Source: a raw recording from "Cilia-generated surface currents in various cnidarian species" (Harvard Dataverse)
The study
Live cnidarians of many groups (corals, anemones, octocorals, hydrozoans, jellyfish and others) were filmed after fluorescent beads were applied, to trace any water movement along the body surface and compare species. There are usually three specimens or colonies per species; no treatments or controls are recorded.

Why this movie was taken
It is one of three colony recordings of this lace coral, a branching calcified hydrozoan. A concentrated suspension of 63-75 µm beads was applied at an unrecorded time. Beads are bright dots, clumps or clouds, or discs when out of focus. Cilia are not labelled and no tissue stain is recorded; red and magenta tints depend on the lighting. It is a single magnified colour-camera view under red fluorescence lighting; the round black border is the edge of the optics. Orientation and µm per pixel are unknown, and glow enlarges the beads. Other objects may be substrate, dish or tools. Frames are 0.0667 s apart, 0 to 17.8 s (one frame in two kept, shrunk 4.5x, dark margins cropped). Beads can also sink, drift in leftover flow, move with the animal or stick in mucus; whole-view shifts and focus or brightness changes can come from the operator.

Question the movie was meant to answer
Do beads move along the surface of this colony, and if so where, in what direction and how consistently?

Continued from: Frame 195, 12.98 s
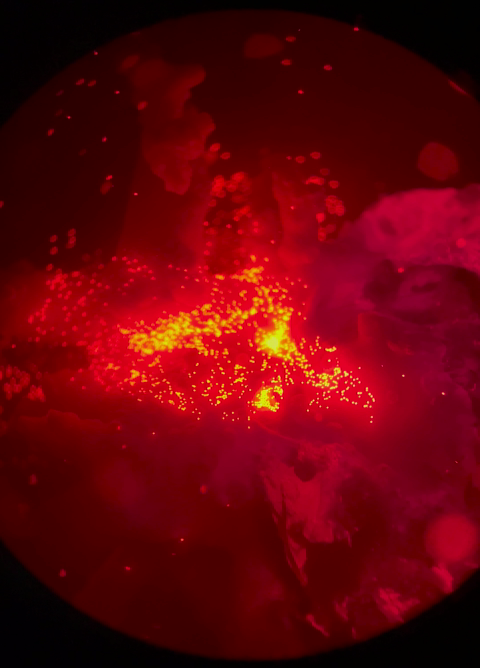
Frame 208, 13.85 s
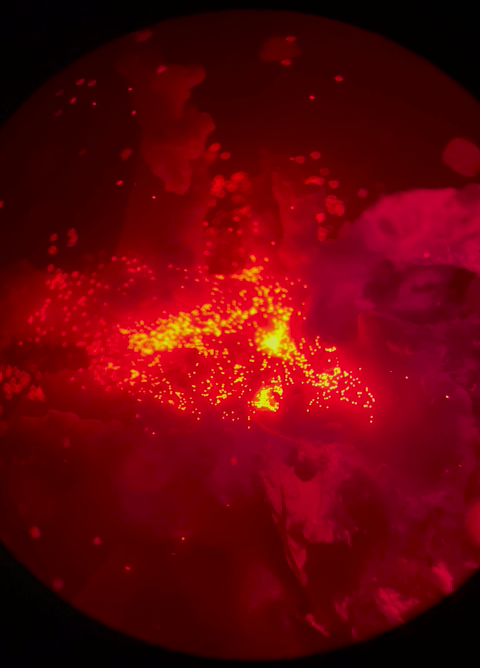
The colony's bead cover is still tightening slowly. The clump beside the hollow below the tip becomes more compact, the strip beside the outer lobe creeps toward the junction by about a tenth of a bead width, and the side arm's outer end moves outward a little more. The tip, outer lobe and lower-edge cluster hold. The strip is now a little slower than before, as it would be if its beads were packing against the patch ahead; fading of the pull itself would look the same.

The outward, baseward drift of free beads beside the junction now looks widespread. The two sharp beads there shift only a bead width or so, and the sharp bead farther out over the substrate moves at least as far in the same direction. This favours a slow dish layer or sinking over a tissue-driven stream. However, a fainter bead nearer the colony moves roughly twice as far, also outward and baseward, so weak local pumping or a faster depth layer remains possible.

Blurred beads below the colony keep heading tipward and sideways over nearly equal distances, while stationary beads there hold. The very large disc over the substrate leaves the view on its more sideways course. Bulk flow persists without sweeping beads off the colony.

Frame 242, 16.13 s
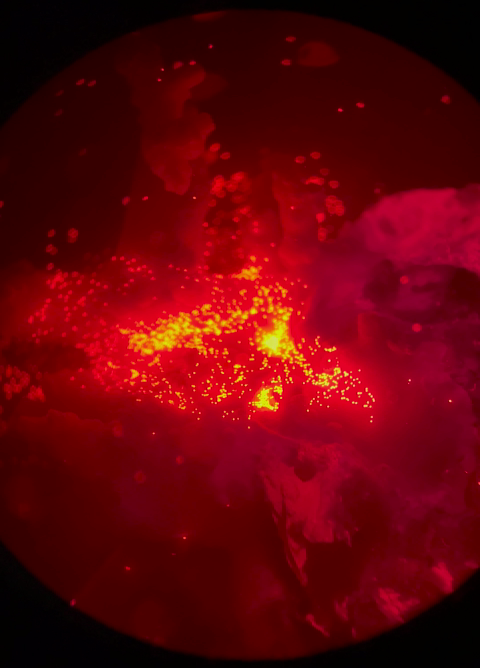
The colony's slow bead transport shows more plainly over this longer 2.3 s. Beads in the strip beside the outer lobe creep toward the junction by about a third of a bead width, and those at the side arm's outer end move outward by as much, all or nearly all in step. Grains near the hollow below the tip draw toward the new clump. The tip and outer lobe hold, and the hollow stays open. The rate is a little below that of some seconds ago but has not stopped, so something still acts on these beads.

The slow outward drift beside the junction has nearly ended, the two sharp beads shifting only one or two bead widths. They are probably settling on the substrate, which is weak support for pumping. Sharp beads beyond the tip go much farther outward and baseward. On the colony's opposite side, another sharp bead moves steadily sideways toward the branches. Slow water therefore also seems to cross the site rather than spread from the tissue.

The faster layer persists. A blurred bead passing the neighbouring branch and several below the colony travel tipward and sideways over similar distances at steady speed, while two emerging beside the junction follow parallel, slightly slower paths. Sheared dish flow remains the simplest explanation for the water.

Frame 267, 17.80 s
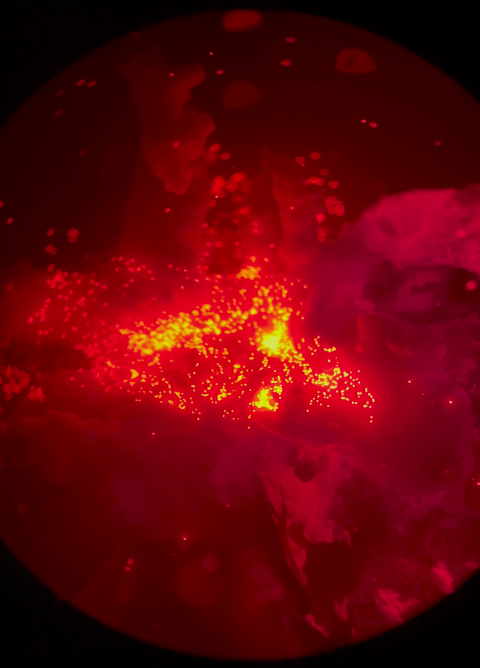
The colony ends the movie with its bead cover still creeping in places. In 1.7 s, beads in the strip beside the outer lobe move about a third of a bead width toward the junction, and the side arm's outer end moves outward by slightly less. The hollow below the tip no longer grows, and the clump at its edge, the outer lobe and the tip hold their pattern. The beads of the strip have thus travelled toward the junction in every interval, long after the fast early losses ended. A single slump does not explain that well; contracting mucus, weak ciliary transport or slow sliding could, and none can be seen directly.

The two sharp free beads beside the junction now shift barely a bead width at most. They have probably settled, so their earlier drift is poor support for steady pumping.

The current persists, however. A sharp bead below the colony and two blurred beads beside the junction travel tipward and sideways over nearly equal distances. Beyond the tip, two sharp beads move outward and baseward, the trailing one closing on a leader that turns more baseward, so even that slow layer is not uniform. Large discs move mainly sideways. Sheared dish flow remains the best explanation, driver unseen.

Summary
Stylasterids in general have a thin living tissue over a calcified skeleton, with feeding and catching polyps in pores; water brings their prey. Here beads report whether that tissue moves material. It bears two kinds of bead movement. From 0.00 to about 4 s beads leave two edges quickly, at first about two bead widths per second: the upper-arm strand moves sideways and tipward into a hollow below the tip, and the side arm's outer end slides outward, with blurred clumps collecting beyond it. From then to 17.80 s a slow creep persists. Beads in the strip between the outer lobe and the junction travel toward the junction patch, which brightens, at about a quarter of a bead width per second and only slightly slower at the end; the side arm's outer end creeps outward; and at about 11 to 13 s the remaining strand parts and its upper portion draws into a clump. The outer lobe and lower-edge cluster move little and the substrate not at all. Free water meanwhile flows tipward and sideways, layered with depth, probably as dish circulation. Cilia, mucus and polyps were not resolved.

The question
Yes, beads move along this colony, but in local streams with different directions. The upper arm moves tipward and sideways, and the side arm outward (both fast until about 4 s, then slow); the strip moves toward the junction throughout, individual beads covering about three to five bead widths. The strip is the most consistent, in the same direction in every interval. It runs against the sideways drift of the visible water, as does the side arm's outer end, so that water is unlikely to drag them. Free beads travel steadily tipward and sideways on both sides of the colony and over substrate, which points to bulk flow. Whether tissue drives the surface movement cannot be decided: gravity, mucus contraction and cilia remain.

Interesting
First, the strip's creep barely fades in 18 s, unlike the early spill. If a bead image is about one bead wide, it is only some 15 to 20 µm per second, far below near-surface ciliary flows of about 270 to 340 µm per second in two black corals (PMC13319206). Beads this large may be held in mucus, or cilia may not be the cause. I am confident of the movement, unsure of its driver. Arresting cilia, and a bead-loaded dead skeleton, would test it.

Second, beads gather into a few patches and vanish at two hollows. These could be pits in the skeleton, edges or feeding pores. I am confident of the places, not of what they are. Mapping pores, staining mucus and turning the branch over would separate gravity from tissue. The two other colonies filmed also show small coherent patches of creeping beads, so this is probably not unique to one branch.

Third, water flows past the branches without sweeping their bead cover away, so this colony may rely on outside current for prey delivery and on mucus for capture. This is speculative. Still-water and controlled-flow trials, with cilia imaged at high speed, would test it.

